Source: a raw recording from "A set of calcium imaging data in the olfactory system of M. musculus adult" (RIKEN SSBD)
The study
In vivo two-photon GCaMP imaging of the adult mouse olfactory system, covering sensory neuron cell bodies, their axon terminals in glomeruli, and mitral/tufted cells. Activity is compared during nasal airflow (natural breathing, artificial sniffing or continuous flow) and during odors at several dilutions.

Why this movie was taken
It is one of several repeated trials at airflow rates 50, 100 and 200 in the same field (anterior4); this is rate 50 (probably mL/min), trial 2. It shows mitral/tufted cell dendrites in olfactory bulb glomeruli. The GCaMP variant and mouse line are not given. Left: fluorescence in gray, brighter when calcium rises. Right: the same field as dF/F against the mean of 0-9 s (black no change, red +30%, yellow +80%, white +150% or more, blue -25%, cyan -50%). Field 509 x 509 µm, 1.99 µm per pixel; 104 frames, 0.429 s apart, 0.0-44.2 s of a 45 s recording. Stimulus times are not recorded; onset at about 13 s is inferred from sampled trials of the series, and the offset is unknown. Frames are a 3-frame running mean, spatially smoothed, without motion or bleaching correction. Sniffs cannot be resolved; fast flicker or banding may be aliasing.

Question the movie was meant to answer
Does mitral/tufted dendrite calcium change with nasal airflow at this rate and, if so, where, when and in which direction?

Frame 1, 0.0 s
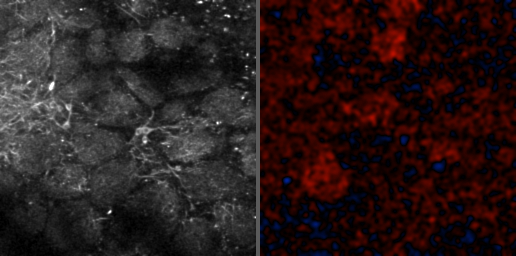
Mitral and tufted cells, the output neurons of the olfactory bulb, send dendritic tufts into glomeruli, where axons of sensory neurons sharing one odorant receptor release glutamate onto them. Here the tufts' GCaMP-filled branches pack into rounded territories, most roughly 50 to 100 µm across, separated by darker seams probably occupied by juxtaglomerular cell bodies, glia and vessels. A few thick, strongly labelled processes branch between glomeruli, and their brightness may reflect indicator content as much as calcium.

In other work, about half of main-epithelium sensory neurons respond to mechanical stimulation as well as to odor (PMC4179545), so air alone can drive glomeruli, while periglomerular and short-axon cells can inhibit the tufts (PMC6565375). The trial asks whether weak airflow raises or lowers dendritic calcium, and whether each glomerulus responds alike.

The system is now in its baseline period, before the inferred onset. Calcium is not uniform: several whole glomeruli, including one in the upper field, one near the center and one toward the lower left, sit modestly above their own 0-9 s mean, by about 8-13%. Their glomerular outlines suggest spontaneous or breathing-coupled input shared by a tuft population. Repeat trials of this field also start slightly bright across the whole field, so the weak, diffuse elevation is probably an effect of scan start or early bleaching.

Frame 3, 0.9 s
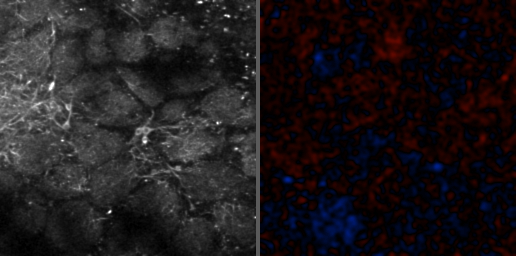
The tufts that began the trial with raised calcium are relaxing, each glomerulus at its own pace. The lower-left glomerulus loses most of its elevation within about 0.4 s and is near its mean by 0.9 s, and the central one also fades. The upper one declines but stays raised by about 7%. This is fast enough for GCaMP to be clearing after a brief burst of shared input, perhaps one breath or a spontaneous event, though the running mean blurs the true rate.

Meanwhile, a dim glomerulus near the lower-left edge and a smaller one in the upper left slip about 5% below their means. Inhibition by periglomerular cells could do this, but so could a quiet gap between bursts, because the 0-9 s reference includes any later activity.

Such glomerulus-by-glomerulus differences argue against bleaching as the sole cause. A similar early fall recurs across the field in repeat trials, and the upper glomerulus starts raised in most of them, so part of this decline probably comes from the start of scanning. Fluctuations of this size before the inferred onset set the bar for an airflow response.

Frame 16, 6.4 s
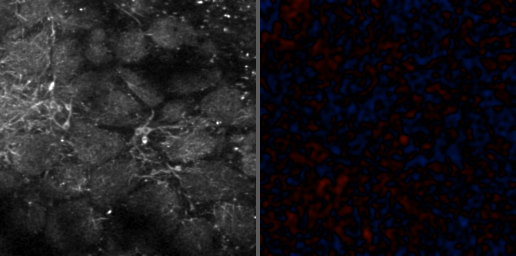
The tufts are still fluctuating one glomerulus at a time without airflow, and these swings go below the mean as well as above it. The upper glomerulus, raised at 0.9 s, undershoots at 2.6 s and is back near its mean by 3.4 s, while the dim lower-left one recovers from its earlier dip. The clearest event is in the small glomerulus just above that one: its tufts fall together by about 10% at 5.6 s, then return to about the mean by 6.4 s. Its neighbours do not follow, so focus drift or bleaching is unlikely.

The dip probably reflects a lapse in ongoing sensory drive or brief periglomerular inhibition, although aliased breathing could contribute. A soma-sized spot beside this glomerulus rises from 3.4 s, peaks at about +35% at 4.3-4.7 s and fades by 6.4 s, probably a juxtaglomerular or tufted cell firing. Its peak precedes the dip, but one coincidence cannot show that it inhibits the tufts.

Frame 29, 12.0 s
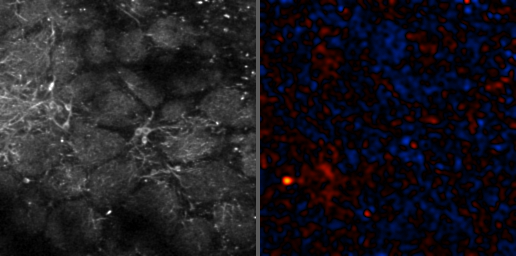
The tufts and nearby cells are still active before the inferred onset, with glomeruli moving in opposite directions. An upper-left glomerulus rises at 7.3-8.2 s, settles by 9.4 s and rises again by 11.2 s, as expected of intermittent shared input. The upper glomerulus that began the trial raised falls by about 7% at 8.2 s and stays low through 12.0 s. Such a long dip probably reflects sustained loss of drive or local inhibition, although a shift in focus could contribute.

The strongest events are in single cells. A soma at the lower border of the right-of-center glomerulus rises from 6.4 s to about +30% at 8.6 s and is quiet by 9.9 s. The soma near the left edge that was active at 4.7 s sits below its mean at 7.3-8.2 s, rises by 10.3 s and reaches about +45-65% at 12.0 s, while the small glomerulus beside it brightens by about 10%. Both are probably juxtaglomerular or tufted cells, the second perhaps sharing that glomerulus's excitation.

From 9.4 s, a finer mottle and paired rises and falls around bright somata accompany a tissue shift of roughly half a micrometre, so isolated spots there are weak evidence of activity.

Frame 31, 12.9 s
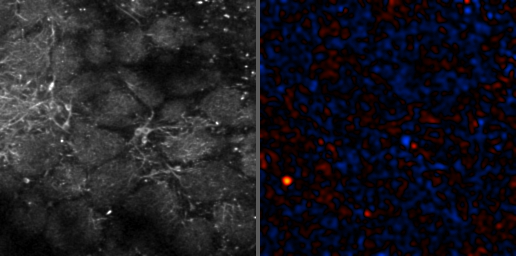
The tufts are returning toward their means as the inferred onset approaches, with no sign yet of an airflow response. The small lower-left glomerulus beside the active soma was raised by roughly 10% from 11.2 to 12.0 s. It is clearly weaker at 12.4 s and only patchily raised at 12.9 s, so its shared excitation has probably ended and GCaMP is reporting calcium clearance. The upper-left glomerulus also fades, more gradually.

The soma itself stays near its peak throughout. Its calcium may clear more slowly than that of thin dendrites, which have more membrane per volume, or the cell may still be firing. This separation weakens the idea that soma and glomerulus simply share one input, though a common start remains possible.

The upper glomerulus remains slightly below its mean, its dip now shallower and patchier. The paired fall and rise at the central bright somata persists, more consistent with a small tissue shift than with opposing activity.

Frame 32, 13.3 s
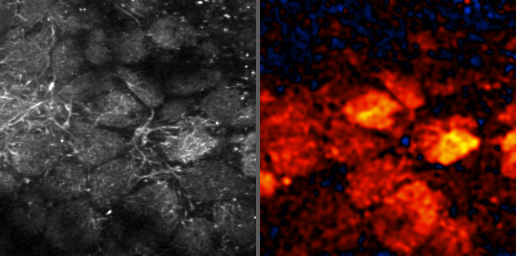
Mitral and tufted cells across the middle and lower field are now strongly excited together, within one frame of near-baseline activity and at the inferred airflow onset. Tufts in the glomerulus right of center rise most, to about +80% or more, and their branches stand out in the raw fluorescence. The upper-central neighbour and one at the right edge reach roughly +50-80%, while lower-central and left-hand glomeruli rise less. The running mean probably makes this onset look slower and smaller than it was.

The response follows glomerular borders, and the upper field stays near or slightly below its mean, so movement or focus drift is an unlikely cause. Airflow probably drives sensory neurons mechanically, with receptor-specific sensitivity setting each glomerulus's gain. Trace odor or a sniff at onset could contribute.

The soma near the left edge fades slightly as the adjacent edge glomerulus brightens to about +50%, further weakening the idea of shared input.

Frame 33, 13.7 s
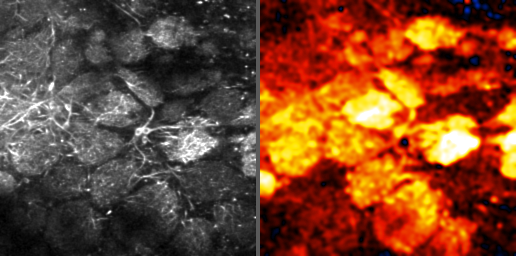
The airflow-evoked excitation is still building and has spread to most of the tuft population. Tufts right of center, at the right edge and in the core of the upper-central glomerulus now reach about +130-150% or more, and left-hand and lower-central ones rise to about +45-75%. The three-frame mean would produce much of this near doubling even from a single abrupt step.

The upper field now joins in: its largest glomerulus jumps from barely raised to roughly +80-100%. Its apparent lag is probably a scanning effect rather than later sensory input. In this and repeat trials, the share of the rise already present one frame earlier grows steadily from the top of the field to the bottom, as expected if airflow began partway through a top-to-bottom scan.

Selectivity persists. Several dim glomeruli at lower left and right of center remain weak, at about +5-20%, consistent with low mechanical sensitivity or local inhibition. A thick process from the narrow upper-central glomerulus toward the central bright somata also rises to about +80%, probably a tufted-cell dendrite carrying synaptic or spike-driven calcium, though tissue movement makes this less certain.

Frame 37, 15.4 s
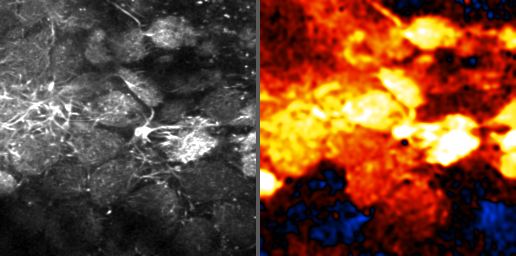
The airflow-evoked excitation peaks and then starts to decay, at different rates in different tufts. Most responding glomeruli are highest at 14.2-14.6 s, several beyond the top of the display scale. By 15.4 s the lower-central ones have dropped from about +90% to +25-40%, and the bright upper one from +150% or more to about +105%, while the tufts right of center remain near the top of the scale. Part of the lower glomeruli's lead comes from their being scanned later in each frame. The bright upper glomerulus, among the strongest responders, loses about half its peak as they do, so response strength alone does not set the decay. Receptor adaptation, transmitter depletion or feedback inhibition probably ends the responses, although airflow may itself have stopped.

The central soma and its dendrites into the right-of-center glomerulus reach about +140% by 14.6 s and stay there, so this is probably a tufted cell sharing that input; movement alone no longer explains its signal.

The dim lower-left glomeruli were themselves raised by about 15-20% at 14.2-14.6 s, then slip patchily about 5% below their means by 15.4 s. The lower-right one barely rises and sinks to about -15%. The same glomeruli dip at this time in repeat trials, so this is a genuine part of the response. Loss of tonic sensory drive or local inhibition could cause it.

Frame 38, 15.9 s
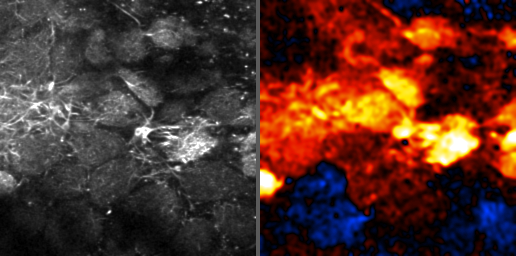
Most tuft populations are now losing calcium together, which suggests that the drive to them has fallen sharply and GCaMP is reporting clearance. In one frame, the bright upper glomerulus drops from about +105% to +50%, those at left from +75% to +30%, and the lower-central ones from +25-40% to +7-14%. The right-of-center tufts begin to fall, from about +143% to +123%. The left-edge glomerulus still sits at the top of the display scale, but its raw fluorescence has been declining since 14.6 s and keeps about three quarters of its peak rise. The central, probably tufted, soma and its dendrites have just begun to fade. Stronger or longer-lasting input probably sustains these tufts.

Suppression also becomes clearer in the lower left, where patchy dips merge into a nearly continuous fall of about 10%, and the lower-right glomerulus stays near -15%. The lower-left dip's sharp edge follows the seam with the lower-central glomerulus, which stays above its mean. This favours a glomerulus-specific loss of drive or inhibition over a focus shift alone. It may have been present earlier, masked by weak excitation or out-of-focus light from active neighbours.

Whether airflow has stopped is not recorded. At rate 200 the same field holds a partial plateau for about 10 s after the same onset, so air is probably still flowing here and the tufts are adapting to it.

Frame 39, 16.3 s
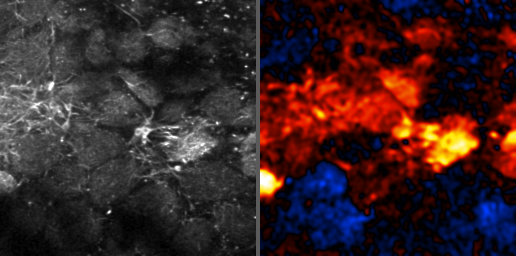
Calcium keeps clearing from the tufts, now including the strongly driven ones, so their drive has probably fallen well below its peak. The left-hand and upper-central glomeruli lose more than half in one frame, from about +30% to +12% and from +70% to +30%, and the bright upper one falls to about +16%. The right-of-center tufts come down to about +80%, and the central, probably tufted, soma fades with them, consistent with shared input. The left-edge glomerulus still reads near +140%, but this is about two thirds of a peak that exceeded the display scale, so it is clearing more slowly rather than holding steady.

Patches of upper-left neuropil, near their mean a frame ago, slip about 5% below it. Loss of tonic drive could explain this as well as inhibition could. The lower-left suppression deepens from about -10% to -15% as its neighbours fade, so lifting of their stray light may still be uncovering it. Its confinement to particular glomeruli still favours lost drive or inhibition, but weak patchy dips across the lower field leave room for a focus shift.

One soma at the lower border of the right-of-center glomerulus does the opposite, climbing from about +20% at 15.4 s to +45% as most tufts decline. It is probably a juxtaglomerular or external tufted cell recruited late or released from inhibition.

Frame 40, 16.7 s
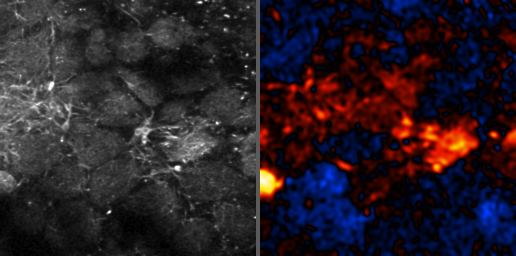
The tufts are still clearing calcium, and the decay now reveals glomeruli that end below their baseline means. The upper-central glomerulus falls from about +30% to +11%, the left-hand ones from +12% to +4%, the narrow upper-central one from about +45% to +16%, and the right-of-center tufts from about +80% to +40%. Losing roughly half or more per frame across tufts of such different amplitude suggests that GCaMP kinetics and the running mean now set much of the time course. The left-edge glomerulus declines more slowly, to about +120% and just over half its peak, so its input probably tapers or its calcium clears slowly.

Thick processes at left and the central, probably tufted, soma stay brighter than the fine neuropil around them, as expected if calcium leaves larger compartments more slowly. The soma below the right-of-center tufts keeps rising, to about +60%, so slow clearance cannot account for it.

The glomerulus below the central ones and parts of the upper field slip about 5% below their means, while the lower-left suppression holds near -16%. Reduced spontaneous drive or feedback inhibition could explain these shallow undershoots, but bleaching or focus drift could too.

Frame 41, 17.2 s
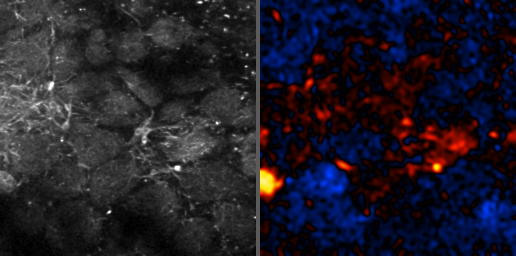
The tufts have nearly finished clearing the airflow-evoked calcium, and most glomeruli are close to or below their baseline means. The right-of-center tufts more than halve again, from about +40% to +17%, while the left-hand and upper-central ones fade to about 0-7%. This steady decline fits passive clearance after the drive has fallen, with no sign of renewed excitation.

The bright upper glomerulus, among the strongest responders, drops from slightly raised to about its mean or just below, and shallow dips now cover more of the upper and right-hand neuropil. Reduced spontaneous drive or feedback inhibition could produce this, though such diffuse change also fits bleaching or focus drift. The lower-left suppression holds at about 17%, outlasting its neighbours' excitation.

Two small structures run against this trend. A bright soma at the lower border of the right-of-center glomerulus has climbed steadily since 15 s and now reaches about +70% as those tufts fade. A thin process or small cell on the border of the suppressed lower-left glomerulus has also turned upward again, to about +35%. Both show the same late rise in repeat trials, so they probably reflect delayed recruitment of particular cells. The left-edge glomerulus also remains strongly raised.

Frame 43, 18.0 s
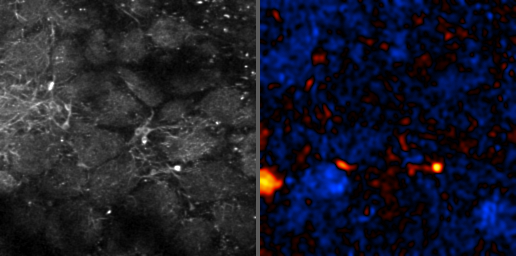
The tufts have now cleared the airflow-evoked calcium almost completely, about 5 s after the response began. Those right of center fall from about +17% to +5% at 17.6 s and to patchy near-mean activity by 18.0 s. The left-hand and upper-central glomeruli also reach their means, and much of the neuropil settles roughly 3-7% below. This shallow, widespread deficit could reflect reduced spontaneous drive or inhibition, but bleaching or focus drift explains it equally well.

The lower-left glomerulus holds near -17%, as does a smaller patch at lower right. These deeper, localized dips favour suppression of particular glomeruli. In other work, suppressed mitral/tufted calcium nearly always accompanied reduced glutamate input (PMC8059884), so lost tonic sensory drive is at least as likely as local inhibition.

The left-edge glomerulus fades from about +100% to +70%, so prolonged input or slow clearance sets it apart. The soma below the right-of-center tufts rises further, to about +85%, and the process bordering the suppressed glomerulus holds near +38%. The soma keeps the same place and outline it had when it fired during baseline, and the tissue has shifted by less than 1 µm, so sustained firing is likelier than displacement.

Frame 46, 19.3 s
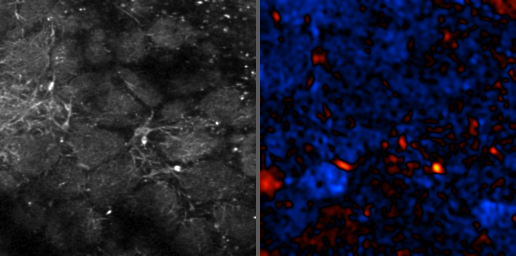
The last strongly excited tufts, in the left-edge glomerulus, are now clearing their calcium, from about +70% at 18.0 s to roughly +23% at 19.3 s. They take about a second to halve, whereas the right-of-center tufts halved nearly every frame. Because GCaMP clearance was faster there, the left-edge tufts' input probably tapered off rather than stopping abruptly, although slower calcium removal is still possible.

The neighbouring lower-left glomerulus stays about 17% below its mean, as does the lower-right patch, so their suppression outlasts nearly all of the excitation. Lost tonic drive or sustained inhibition could explain this. The soma below the right-of-center tufts and the process bordering the suppressed glomerulus stay raised, at about +60% and +32%, as two cells or processes still active after most tufts have fallen silent. The shallow deficit across the left and upper neuropil also becomes more continuous, which could equally reflect bleaching or focus drift.

Tufts in a dim area at the lower left cross to about 3% above their mean from 18.9 s. They have been climbing steadily out of the dip that followed their brief excitation, so this looks like recovery rather than a second airflow response.

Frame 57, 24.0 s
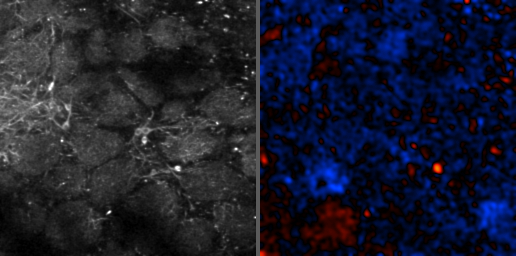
Most tufts have reached a quiet, slightly depressed state, while a few cells and glomeruli keep their own slow course and then change together near the end of this interval. The lower-left rise now fills one rounded glomerulus, building over 3-4 s to about +10% at 22.7-23.6 s, then easing slightly by 24.0 s. Such a slow rise is unlike the abrupt airflow onset and probably reflects returning tonic drive or release from inhibition.

Just above it, the suppressed glomerulus stays about 12-17% below its mean, and the lower-right patch near -17%. Opposite signs in adjacent glomeruli argue against bleaching as the sole cause. A thin process or small cell on the suppressed glomerulus's border fades after 20.2 s and is gone by 23.2 s while the suppression continues, so its calcium signal does not track that suppression. The left-edge tufts hold near +20-25% until 21.0 s, then clear by about 23.6 s, supporting prolonged, tapering input.

The soma below the right-of-center tufts holds a plateau of about +80-90% from 19.7 to 22.7 s, long after those tufts fell silent, then halves between 23.2 and 24.0 s. In the same field at rate 200, the tufts' sustained excitation collapses at about the same time, which suggests that airflow ends near 23 s in these trials.

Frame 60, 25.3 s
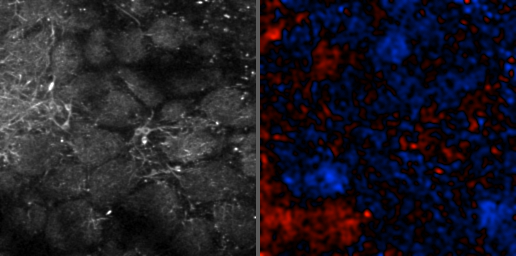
The tufts are changing state in several separate glomeruli at once, probably because the airflow has just ended. The glomerulus at the lower-left edge, near its mean at 24.0 s, rises to about +15% by 25.3 s. It rises at this same time in repeat trials at rates 50, 100 and 200, so this is probably a response to the end of airflow rather than spontaneous activity. Responses to stimulus offset are known among bulbar juxtaglomerular cells and glomeruli after odor (PMC3578271). Rebound from suppression during flow, or renewed sensory input, could produce it here.

An upper-left glomerulus fills in from a patchy core to about +10% over 1.3 s, and weak, patchy recovery appears in the right-of-center tufts. The shallow deficit across the left and central neuropil lifts at the same time, as it also does in repeat trials. Bleaching cannot reverse this way, so reduced drive or inhibition during airflow better explains much of that deficit.

The suppressed lower-left glomerulus and lower-right patch still hold near -15%, and the upper glomerulus that was raised at 0 s stays about 11% low, so recovery is selective. The soma below the right-of-center tufts falls from about +45% to near its mean, completing the collapse of its long plateau. A loss of its airflow-driven input explains this better than movement out of focus.

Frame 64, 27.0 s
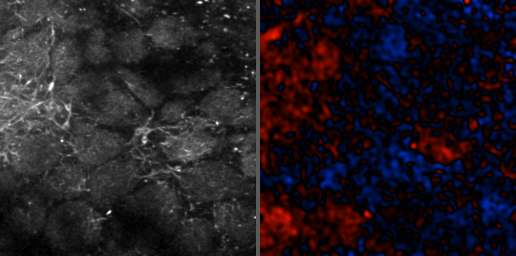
The longest-suppressed tufts, in the lower-left glomerulus, are now regaining calcium, about 11 s after their dip appeared. They hold near -15% until 26.2 s, then recover within about 0.9 s to roughly -8%, with patches near the mean. The lower-right patch also becomes shallower, from about -14% to -7%. Coming about 3 s after the probable end of airflow, this return suggests that tonic drive resumed or inhibition lifted. It rules out bleaching as the main cause of this dip, though a focus shift could contribute.

Excitation is also returning selectively. The densely labelled left-hand dendrites rise together to about +5-10%, mostly by 26.2 s, and the right-of-center tufts gather into a core of about +10% by 27.0 s. The upper-left glomerulus peaks near +15% at 26.2-26.6 s and eases, while in the lower left the edge glomerulus strengthens as its neighbour fades. These staggered, small changes fit rebound or resumed spontaneous and breathing-coupled input after the airflow, not a second airflow response.

The upper glomerulus stays about 9% low, and neuropil below the central somata is slightly below its mean, so recovery is incomplete.

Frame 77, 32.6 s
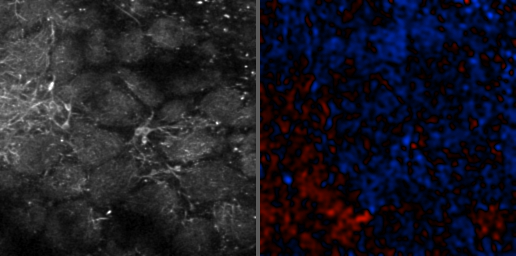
The tufts remain in spontaneous or breathing-coupled activity, with small, staggered glomerular events and no second field-wide airflow response. The right-of-center core returns to about its mean by 27.9 s, and the upper-left glomerulus halves by then and is nearly gone by 28.8 s. A lower-central glomerulus rises weakly at 27.9 s and clears by 28.8 s, while a lower-right one appears by 30.0 s, reaches only about +7% at 30.9 s and persists more weakly. The recovery noted earlier was therefore partly transient.

In the lower left, the edge glomerulus fades as excitation persists in its neighbour and, by 32.6 s, extends upward into or beside the formerly suppressed glomerulus, which reaches its mean. This suggests drive there has returned or inhibition has lifted.

Elsewhere, the upper and central neuropil sinks gradually to about 5-10% below its mean. Reduced tonic drive could explain this, but fixed bright-dark pairs along the left-hand processes and central soma show tissue displacement, so focus drift or bleaching is at least as likely.

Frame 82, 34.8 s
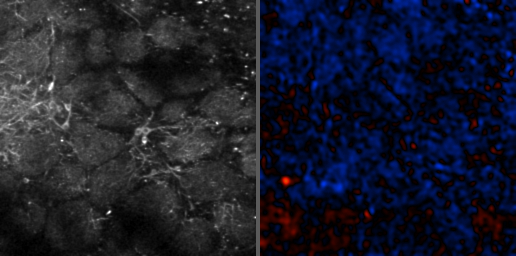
The tufts are losing their latest spontaneous or breathing-coupled recovery across the left side, while separate glomeruli at the lower margin keep their own rhythm. The left-hand tufts and the formerly suppressed lower-left glomerulus had returned to about their means, with small raised patches, but fade from 33.0 s. By 34.8 s that glomerulus is patchily about 9% low again, so the return of drive noted at 32.6 s was transient. The lower-left edge glomerulus stays slightly raised, and the lower-right one peaks at about +11% at 33.9 s before easing, as expected of independent, receptor-specific inputs.

A soma beside the dipping glomerulus, the cell active at 12 s, starts to rise from about 15% below its mean at 33.0-33.5 s and reaches about +20-35% by 34.8 s. It and the tufts change within a frame of each other, so their order cannot be resolved; the cell could help start the dip if it is inhibitory, or both could follow another input. Its joint rise with that glomerulus at 12 s shows no fixed relationship. Lateral tissue position does not change measurably here, so movement is an unlikely cause of its appearance.

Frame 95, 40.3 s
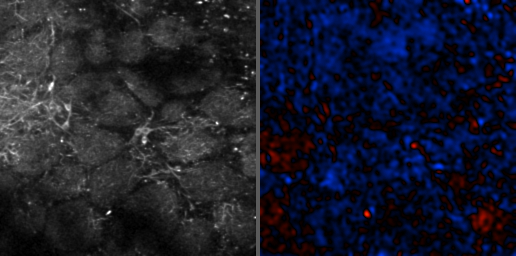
The tufts remain in spontaneous or breathing-coupled activity, with separate glomeruli rising on their own schedules and no second airflow response. A left-hand glomerulus just below the densely labelled dendrites gains calcium slowly, patchy at 36.5 s and fuller but still only about 3-4% above its mean by 40.3 s. The lower-right glomerulus rises again to about +11% at 38.6 s and then eases, while the lower-left edge one stays at about +5% as its neighbour fades by 35.6 s. Such slow, staggered changes suggest drifting tonic drive or inhibition in each glomerulus.

The soma near the suppressed lower-left glomerulus loses its signal by 36.5 s, yet the dip persists then, partly lifts around 37.8-38.6 s and returns by 39.5 s without it. This argues against the cell being needed to sustain the dip.

The upper glomerulus stays about 12% below its mean, perhaps through lost drive, though bleaching or focus drift could contribute.

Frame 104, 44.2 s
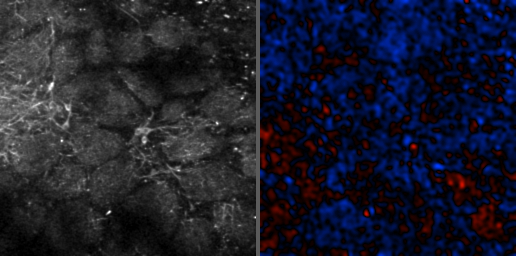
The tufts end the trial in spontaneous or breathing-coupled activity, with single glomeruli changing over seconds and no second airflow response. The left-hand glomerulus strengthens to about +8% by 42.0-42.5 s, then breaks into weaker patches by 44.2 s. A small territory below the right-of-center tufts gains a core near +10% from 41.2 s and keeps it, while the lower-right glomerulus eases. A dim lower-left glomerulus sinks to about 6% below its mean by 43.8 s as tufts just above it recover patchily. These opposing changes probably reflect separate shifts in sensory drive or local inhibition. The upper glomerulus remains about 10% low, with bleaching or focus drift still possible.

Within this trial, weak airflow probably evoked one brief, graded calcium rise in most glomeruli, suppression in a few, and late or long-lasting activity in the left-edge tufts and a border soma. These features recur in repeat trials of this field, which makes chance fluctuation unlikely. Most fluctuations after the response cleared are no larger than those in baseline and need no airflow to explain them.

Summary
Mitral and tufted cells gather sensory input through dendritic tufts in glomeruli, where local interneurons can inhibit them. From 0 to 12.9 s their calcium fluctuated by about 10%, one glomerulus at a time, probably from spontaneous or breathing-coupled drive. At 13.3 s tufts across the middle and lower field were excited together, and the upper field appeared to follow by 13.7 s, a lag explained by top-to-bottom scanning. Most responding glomeruli peaked at 14.2-14.6 s, the strongest beyond +150% and others only weakly. The likely source is sensory neurons that differ in their sensitivity to airflow.

By 18.0 s calcium had cleared from nearly all tufts. The left-edge glomerulus declined more slowly, to about +20% by 19.7 s, and reached its mean at about 23.6 s. A lower-left glomerulus and a lower-right patch fell about 15-17% below their means from roughly 15 s, and both largely recovered at 25-28 s. One soma below the right-of-center tufts rose late, held about +60-90% until 23 s and then fell. Afterwards, small staggered rises and falls continued to 44.2 s, without a second field-wide excitation.

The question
Yes, dendritic calcium changes, in both directions. It rose at 13.3-14.6 s, near the inferred airflow onset, in most but not all glomeruli and with graded strength (13.3 s frame). The rise was at least ten times larger than baseline swings, and it began on the same frame in the repeat trials examined at rates 50, 100 and 200. A few glomeruli then stayed below their means for about 10 s. Each dip is only slightly larger than baseline swings, but the same glomeruli dip in the other rate-50 trials, so focus drift is unlikely to be the main cause.

Stimulus times are not recorded and no trial without airflow was examined, so airflow remains the probable cause, not a proven one. At rate 200 the same field keeps a plateau that collapses at 23-24.5 s. If all trials share one schedule, airflow lasted about 10 s, and most tufts here adapted within 5 s while air still flowed. Single trials at 100 and 200 hint at more sustained excitation and shallower suppression at higher flow; more trials are needed to establish rate dependence.

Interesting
1. The lower-left and lower-right glomeruli stayed low for about 10 s (16.7 and 23.6 s). They may have lost tonic sensory drive or received lasting inhibition. In other work, suppressed mitral/tufted calcium usually accompanied reduced glutamate input (PMC8059884), which favours lost drive. Confidence is high for the dip, low for its cause. Imaging glutamate and calcium together, with GABA-receptor block, would separate these.

2. The soma below the right-of-center tufts rose from 15.0 s, peaked near +90% at 21.0-21.5 s and collapsed at 23.2-25.3 s, although its neighbouring tufts had cleared by 18 s. It may be a juxtaglomerular cell recruited late or released from inhibition during flow. A late rise recurs in repeats, but with variable duration. Confidence is moderate for the event, low for cell type. Cell-type labelling and varied airflow durations would test this.

3. The lower-left edge glomerulus rose to about +15% at 24.0-25.3 s, and did so at the same time in the repeats examined. This is probably a response to the end of airflow, by rebound or renewed input. Confidence is moderate, because the offset is inferred. Varying the airflow duration should shift the rise if it follows offset.

